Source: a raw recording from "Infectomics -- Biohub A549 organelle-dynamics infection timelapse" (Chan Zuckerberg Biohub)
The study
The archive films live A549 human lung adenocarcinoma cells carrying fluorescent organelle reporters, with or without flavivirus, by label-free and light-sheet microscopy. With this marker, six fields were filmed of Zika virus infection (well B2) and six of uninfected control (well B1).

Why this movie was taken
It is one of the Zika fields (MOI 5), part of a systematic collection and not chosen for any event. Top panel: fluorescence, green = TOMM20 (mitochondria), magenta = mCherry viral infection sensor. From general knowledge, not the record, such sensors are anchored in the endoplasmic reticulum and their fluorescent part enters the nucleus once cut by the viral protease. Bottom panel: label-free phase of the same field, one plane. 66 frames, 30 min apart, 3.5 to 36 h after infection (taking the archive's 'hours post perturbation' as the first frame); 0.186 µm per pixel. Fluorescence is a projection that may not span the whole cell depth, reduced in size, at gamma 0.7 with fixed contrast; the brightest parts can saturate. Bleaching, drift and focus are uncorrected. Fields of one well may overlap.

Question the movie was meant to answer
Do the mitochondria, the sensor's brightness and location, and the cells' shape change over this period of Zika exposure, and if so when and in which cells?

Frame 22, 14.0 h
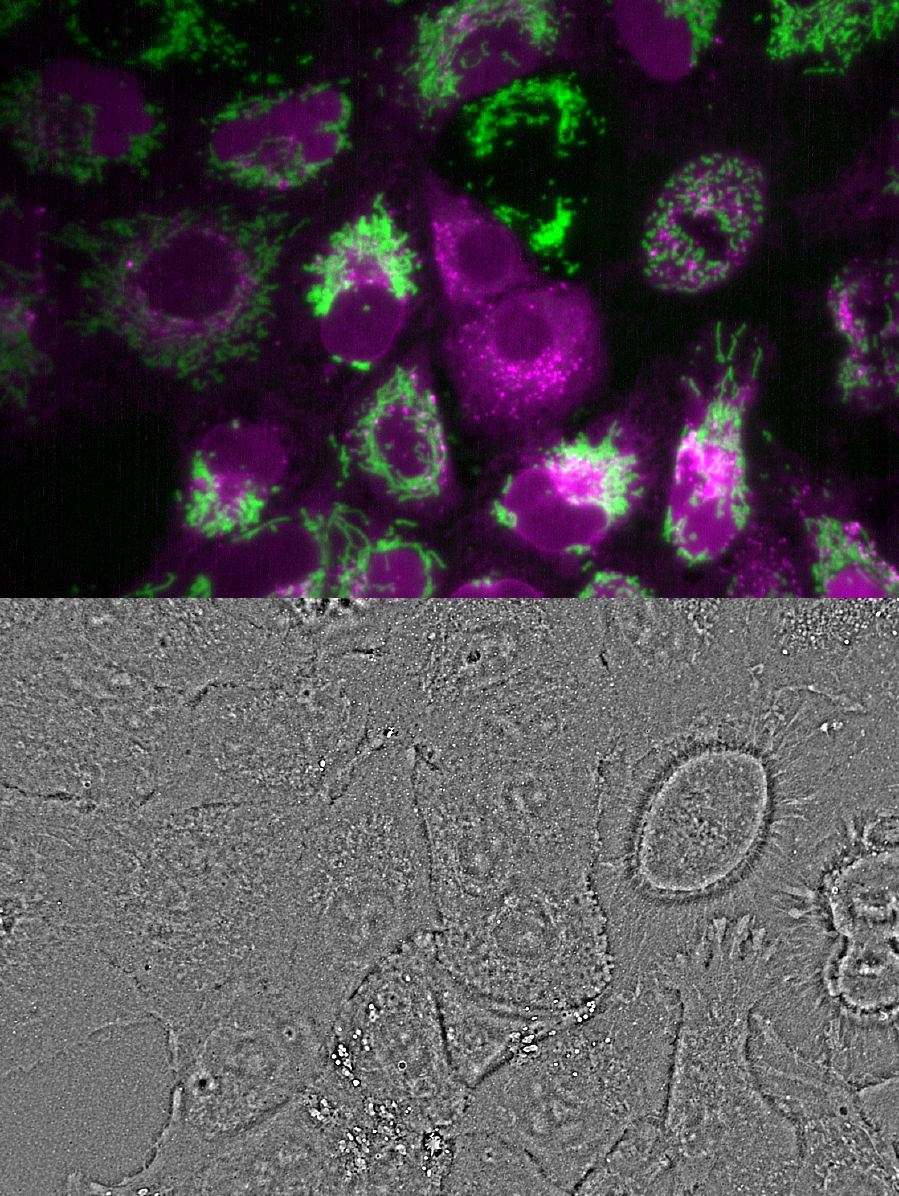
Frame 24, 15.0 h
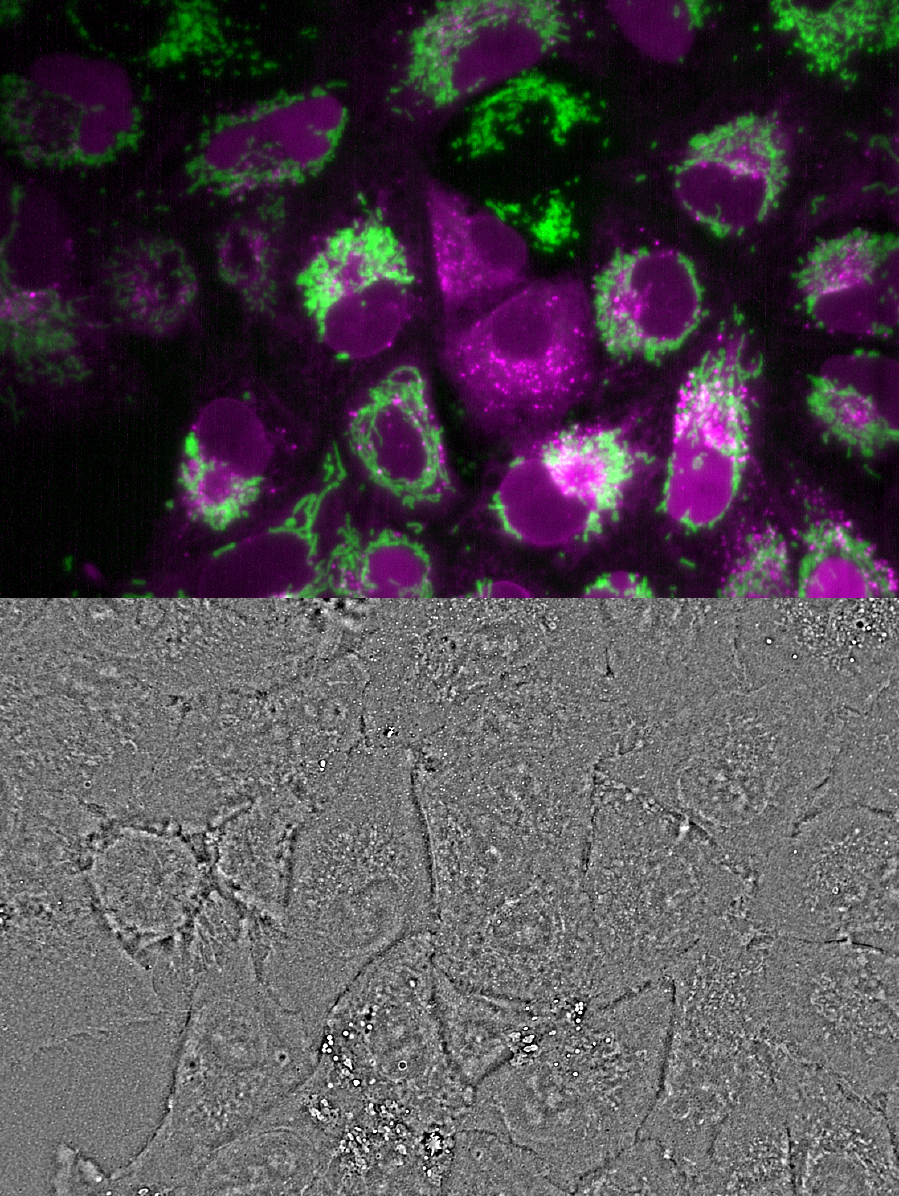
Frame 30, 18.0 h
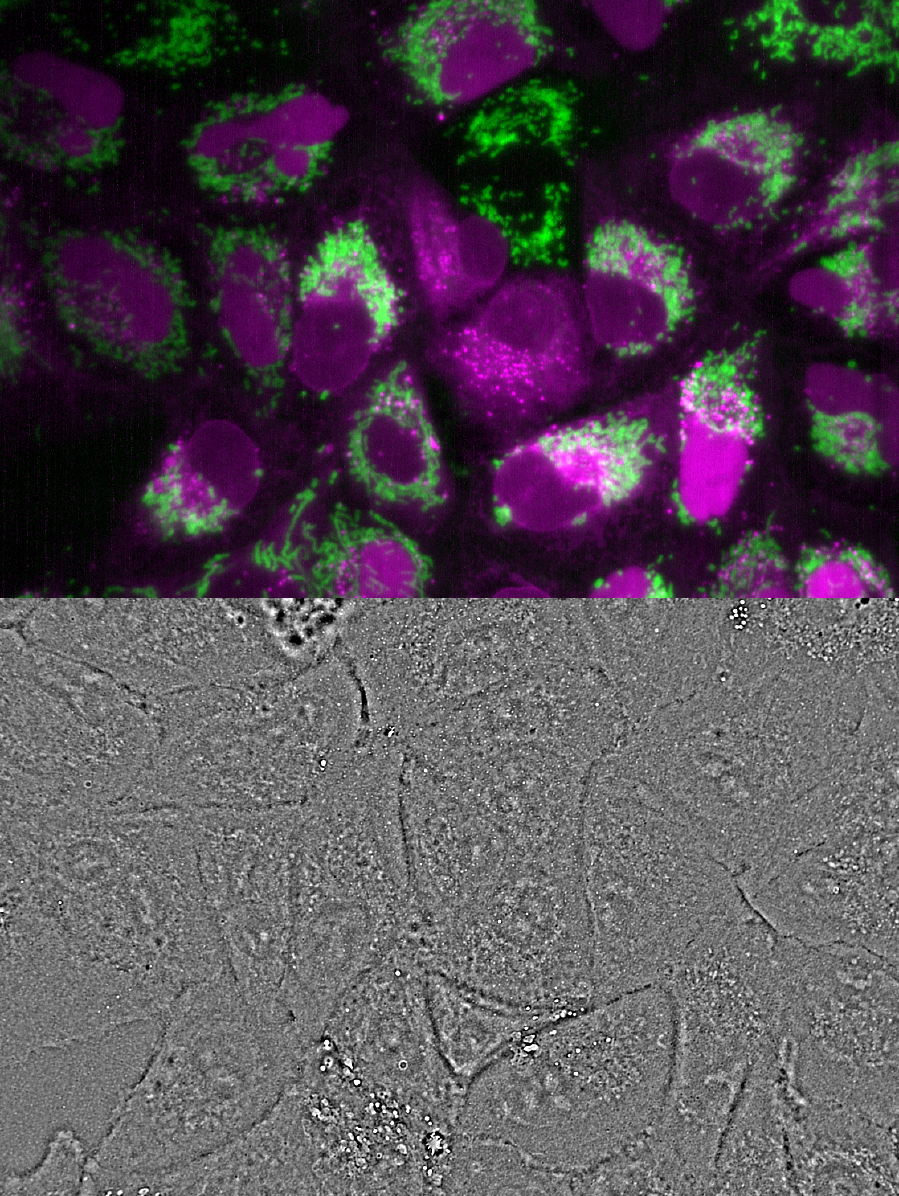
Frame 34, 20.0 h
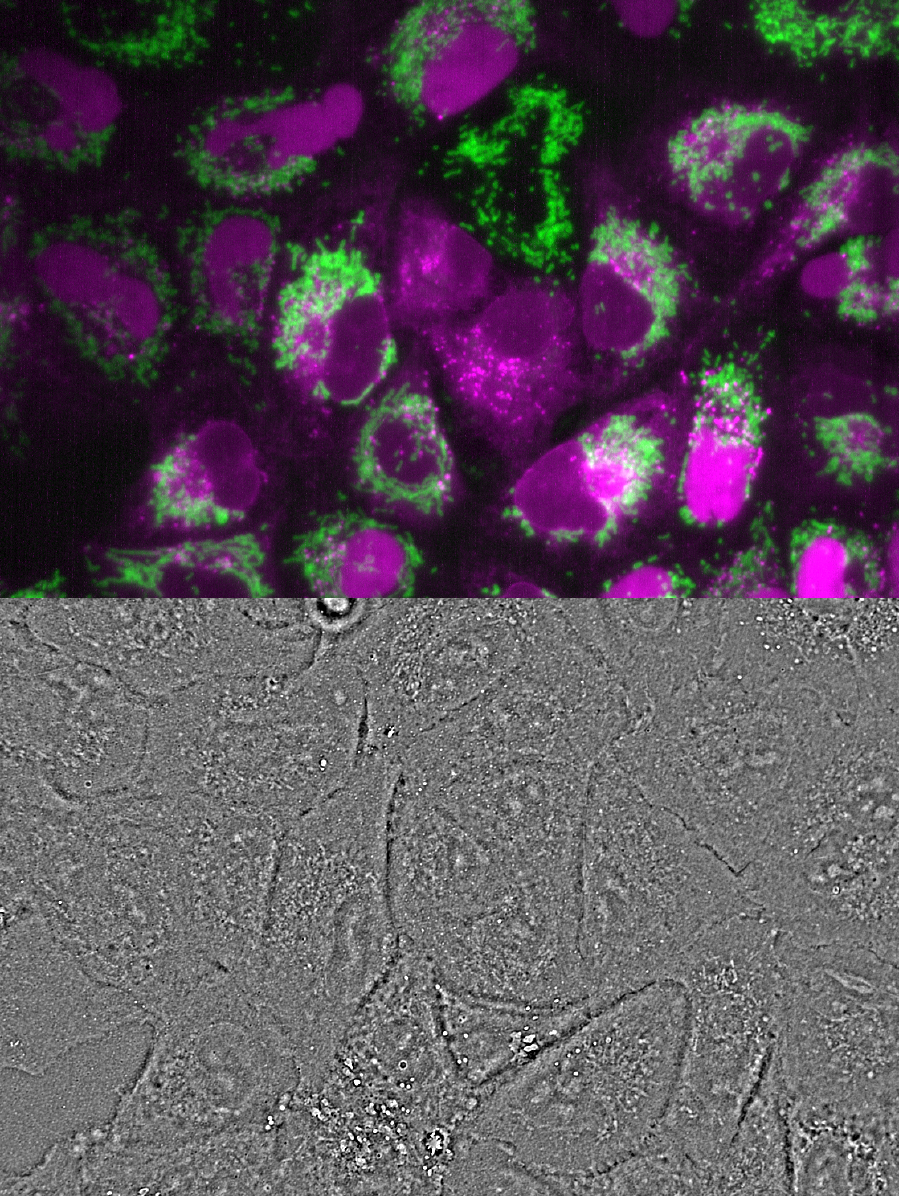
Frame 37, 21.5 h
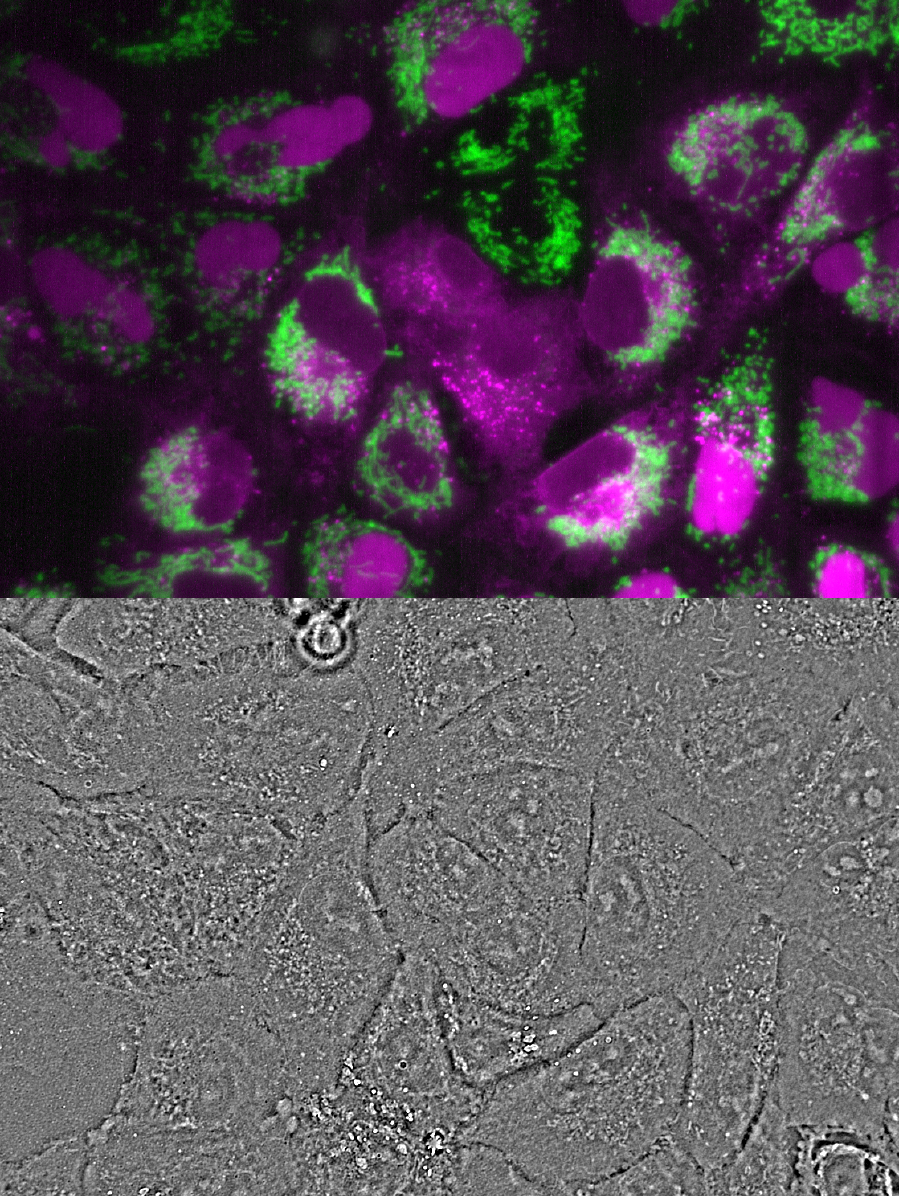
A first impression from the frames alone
Sister cells seem to share sensor fate, as if infection state were set before division. Seen: both left-pair daughters (born about 14.5-15 h) develop moderately bright nuclei and coarse cytoplasm within about an hour of each other. At the right edge (division at 14 h), the two nuclei I read as sisters both become bright. The two daughters of the 14 h metaphase cell both stay dim with intact networks. The narrow cell is probably one daughter of the cell that rounded at 13.0 h; the corner cell appears at 14.0 h, the two nuclei saturate together by 20 h, and both are lost or collapse at 27-28 h, so they could be the missing sister pair. Inference: mothers were already infected, or already permissive, when they divided, and daughters inherited viral load or host state. If so, Zika-positive A549 cells pass through mitosis and sisters are not independent samples.

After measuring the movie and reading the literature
Sister cells share Zika sensor fate after division
In 20 of 21 dividing lung cancer cells followed during Zika exposure, the two daughters ended up alike at 23 hours, both with the infection sensor on or both with it off, whereas unrelated nearby cells agreed only about half the time; why they agree was not tested.

The tests that would show what sisters inherit, such as staining viral RNA in tracked newborn sisters, cannot be run on these movies. What can be counted is whether they agree, and they do: 20 of 21 sister pairs had the same sensor state 23 h after Zika exposure, in five fields of one well.

In the main movie, the left pair born near 15 h and the right-edge pair born near 14 h are true sisters, and all four nuclei become bright. The daughters of the 14 h metaphase cell stay dim, as does a pair born near 9.5 h. The suggested narrow/corner pair is not a sister pair.

Across fields, ten pairs were both on and ten both off. Non-sisters within 37 µm agreed in 55 of 107 cases. Shuffling partners within fields never matched the observed similarity in 20,000 trials, and agreement holds without the main field, without uncertain lineages, and with an absolute threshold. Position does not explain it, and families born in the same half-hours had opposite outcomes. Projection could blur single nuclei but should affect neighbours as much as sisters.

Some results are weaker. A laxer threshold gives 4 of 21 discordant at 23 h and 5 of 19 at 27 h. At 18.5 h the signal is only partly separated. Correcting for cytoplasmic sensor leaves 4 of 21 discordant, still fewer than expected. Sisters also share sensor brightness, mothers with dim cytoplasm tend to give on-families, and I did not score control sisters, so inherited reporter properties are not fully excluded. Close onset timing is suggested but not established, because six of ten on-families were already above threshold when tracking began. Death is not always shared: in three pairs one sister was lost before the other, though I did not compare this with unrelated cells.

My inference is that the outcome is set in the mother. Nine of ten on-family mothers showed no clear nuclear accumulation before mitosis, but their ratios do not separate them from mothers of off-families, and one off-family mother had a high ratio. Inherited infection is the leading reading, since divisions came 7-21 h after exposure; inherited permissiveness, known for adenovirus in A549 (PMC11542551), remains a serious alternative. The first reader's interpretation is therefore only partly supported.

The record has no paper, and my searches found no tracked sister comparison for a flavivirus. The practical consequence, limited to this well and sensor, is that sister cells should not be treated as independent samples.

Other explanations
1. Inherited host permissiveness rather than inherited virus, about 30%. For: nominal MOI 5 yet about half of cells are on; A549 clones carry heritable adenovirus susceptibility (PMC11542551). Against: nothing here; not separable from infection.
2. Inherited reporter properties (brightness, leaky nuclear signal), about 10-15%. For: sisters share cytoplasmic sensor level (p = 0.003), dim-cytoplasm mothers tend to give on-families (rho -0.49, p = 0.03), some clones lack sensor, and control sister pairs were not scored. Against: nuclear residual still matches, dim pairs can be dropped, an absolute threshold gives 1 of 21 discordant, and control nuclei rarely exceed N/C 1 at frames 40 and 48.
3. Local virus dose or neighbour spread, about 5%. Against: 55 of 107 neighbours agree.
4. Shared cell-cycle timing, under 5%. Against: families born in the same frames have opposite outcomes.
5. Scoring bias or tracking error, under 5%. Clicking was not blinded; the uncertain pairs were chosen after scoring.
6. Projection, focus or display. A projection can mix cytoplasm over a nucleus and misclassify a cell, and may explain some threshold-dependent discordance. It should affect neighbours as much as sisters, so it does not predict sister-only agreement. Gamma was undone; the saturated narrow and corner cells are not among the pairs.

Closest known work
Nearest: PMC11542551 (passages read). A549 clones differ in adenovirus early expression through a cell state with memory over 9 weeks. Same: cell line, heritable infection outcome. Differs: DNA virus and clonal isolates; the passages I read show no tracked sisters. Left as new: tracked sister concordance of a Zika sensor across 21 divisions.
Seen only as abstract openings in search results, not opened:
PMC6418128: sister mouse stem cells have correlated, synchronous transcription; no infection.
PMC5671993: HSV-1 onset varies by over 3 h between cells; no sister comparison in the opening.
PMC9640912: protease-cleaved live dengue reporter; no lineage analysis in the opening.
PMC5180086: Zika causes mitotic abnormalities in neural progenitors; not daughters' infection outcome.
Six searches over open titles and abstracts found no tracked sister comparison for a flavivirus.

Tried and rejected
- Automatic nuclear segmentation: unreliable for dim nuclei; replaced by clicked positions with local refinement.
- Forward tracking from frame 31: drifted by frame 48, so frames 40 and 48 were re-clicked.
- Some clicked samples at frame 31 fell on granular cytoplasm (for example 000000 D) and were excluded by a texture limit.
- Mother's pre-mitotic N/C as predictor: not significant.
- Synchronous onset: downgraded because 6 of 10 families are left-censored, and one differs by 7 frames.
- Narrow and corner cells as sisters: rejected.
- High-zoom lineage checks in 000000 and 001000 could not be displayed; those lineages rest on every-frame half-size sheets. High-zoom checks in 001001 A and 002001 C, D, E succeeded.
- A pair already split at frame 1 (000000) was not used.
- Frame-wide display steps, as near frame 31, act on all cells of a field together and cannot make sisters alone agree.

